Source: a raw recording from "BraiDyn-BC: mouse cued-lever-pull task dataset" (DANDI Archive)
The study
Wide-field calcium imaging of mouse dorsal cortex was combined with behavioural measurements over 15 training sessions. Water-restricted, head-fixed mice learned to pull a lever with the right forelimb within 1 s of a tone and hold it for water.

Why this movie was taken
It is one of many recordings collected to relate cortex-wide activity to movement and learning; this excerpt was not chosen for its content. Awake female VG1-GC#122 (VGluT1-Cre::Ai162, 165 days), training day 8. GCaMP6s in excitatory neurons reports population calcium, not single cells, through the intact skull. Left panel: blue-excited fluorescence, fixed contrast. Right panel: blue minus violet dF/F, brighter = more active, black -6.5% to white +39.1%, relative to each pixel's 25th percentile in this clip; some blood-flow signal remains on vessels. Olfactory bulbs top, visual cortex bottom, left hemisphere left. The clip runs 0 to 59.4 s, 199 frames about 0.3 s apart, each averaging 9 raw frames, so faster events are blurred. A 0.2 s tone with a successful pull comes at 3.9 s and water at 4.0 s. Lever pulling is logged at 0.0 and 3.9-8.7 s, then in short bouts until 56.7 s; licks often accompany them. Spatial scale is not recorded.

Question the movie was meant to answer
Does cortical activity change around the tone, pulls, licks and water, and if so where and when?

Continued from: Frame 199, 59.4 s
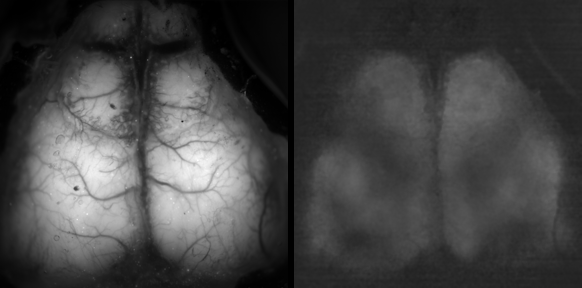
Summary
Excitatory neurons across the dorsal cortex work as linked regional networks, and GCaMP6s reports their summed calcium. Over this minute, activity moved among three largely bilateral patterns: limb and trunk somatosensory cortex, medial frontal with lateral (probably whisker-related) cortex, and posterior (probably visual) cortex. The limb pattern followed pulls: away from bursts, it rose on both sides from about 3% below reference just before a pull to about 8% above it 0.6-0.9 s later, with a sinus signal, probably vascular, near onset. Limb cortex stayed engaged during the long pull after the tone and water, and activity spread widely at 7.8-8.7 s.

Ten brief bursts interrupted this cycling, near 2.7, 14.1, 16.8, 18.6, 27.6, 30.9, 38.4, 48.3, 52.8 and 59.1 s. Most collapsed within about 0.6-0.9 s; that at 38.4 s persisted in posterior cortex, and that at 52.8 s decayed more slowly. Their reach varied from near-global to region-sparing. Several were followed by a dip and a regional rebound; the limb phases that came next fit the logged pulls better than the bursts. Reduced firing probably contributes to the dips, with residual haemodynamics. Long-range cortical and thalamic connections could coordinate these patterns, but the movie does not reveal their drive.

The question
Partly yes. Pulls are followed within about a second by bilateral limb, forelimb and anterolateral activity, including after the bouts at 11.6, 22.5, 25.7, 29.4, 32.2, 43.0, 46.1 and 55.8 s; two later sessions of this mouse show the same response. It is not clearly left-sided, as a right-forelimb pull would predict: only 18.5-20.1 s ends with a left bias, and several pulls favour the right. Licks usually accompany pulls, so the two cannot be separated. At the single tone (3.9 s), medial frontal, midline and posterior cortex rise, but a burst 1.2 s earlier and the pull and water within about 0.1 s leave tone and reward effects unresolved. Large changes also occur without the task: the bursts at 2.7 and 59.1 s have no pull or lick, and that at 52.8 s precedes both by about 0.6 s.

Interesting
1. Bursts recur irregularly, about 2-11 s apart. Seven of ten fall within or just beside logged pulls, often at onset, but this is not clearly above chance, and body movement is not raised at most of them (lowest of the clip at 2.7 s). Similar bursts appear in two other sessions of this mouse, most often in one, and events this large and abrupt do not in clips from two other mice of the line. They could be interictal-like discharges, known in other GCaMP6 lines (PMC5604087), or preparation, whisking or arousal. I am confident that they are mainly neuronal, unsure of the cause; their varied footprints fit one stereotyped discharge poorly. Electrical recording with face and limb video, compared with littermates lacking GCaMP, would test this.

2. Probable visual cortex is spared at 27.6, 48.3 and 52.8 s, yet joins strongly at 14.1 and 30.9 s and dominates near 39 s. Interictal-like events in other lines often miss visual cortex (PMC5604087), which fits only the first group. Local inhibition or changing thalamic drive could gate recruitment. The variation is clear, the mechanism a guess. Interneuron imaging, retinotopic mapping and local silencing of inhibition would test it.

3. Limb cortex usually sinks below reference just before a pull, often with frontal-lateral activity, and then becomes active on both sides, sometimes more on the right (6.9, 39.9, 53.7, 57.0 s). Preparation followed by sensory feedback, or bracing by the left limb, could explain this. Confidence is good for the order, low for the cause. Tracking both forelimbs and posture across many pulls, and passive limb displacement, would separate these.

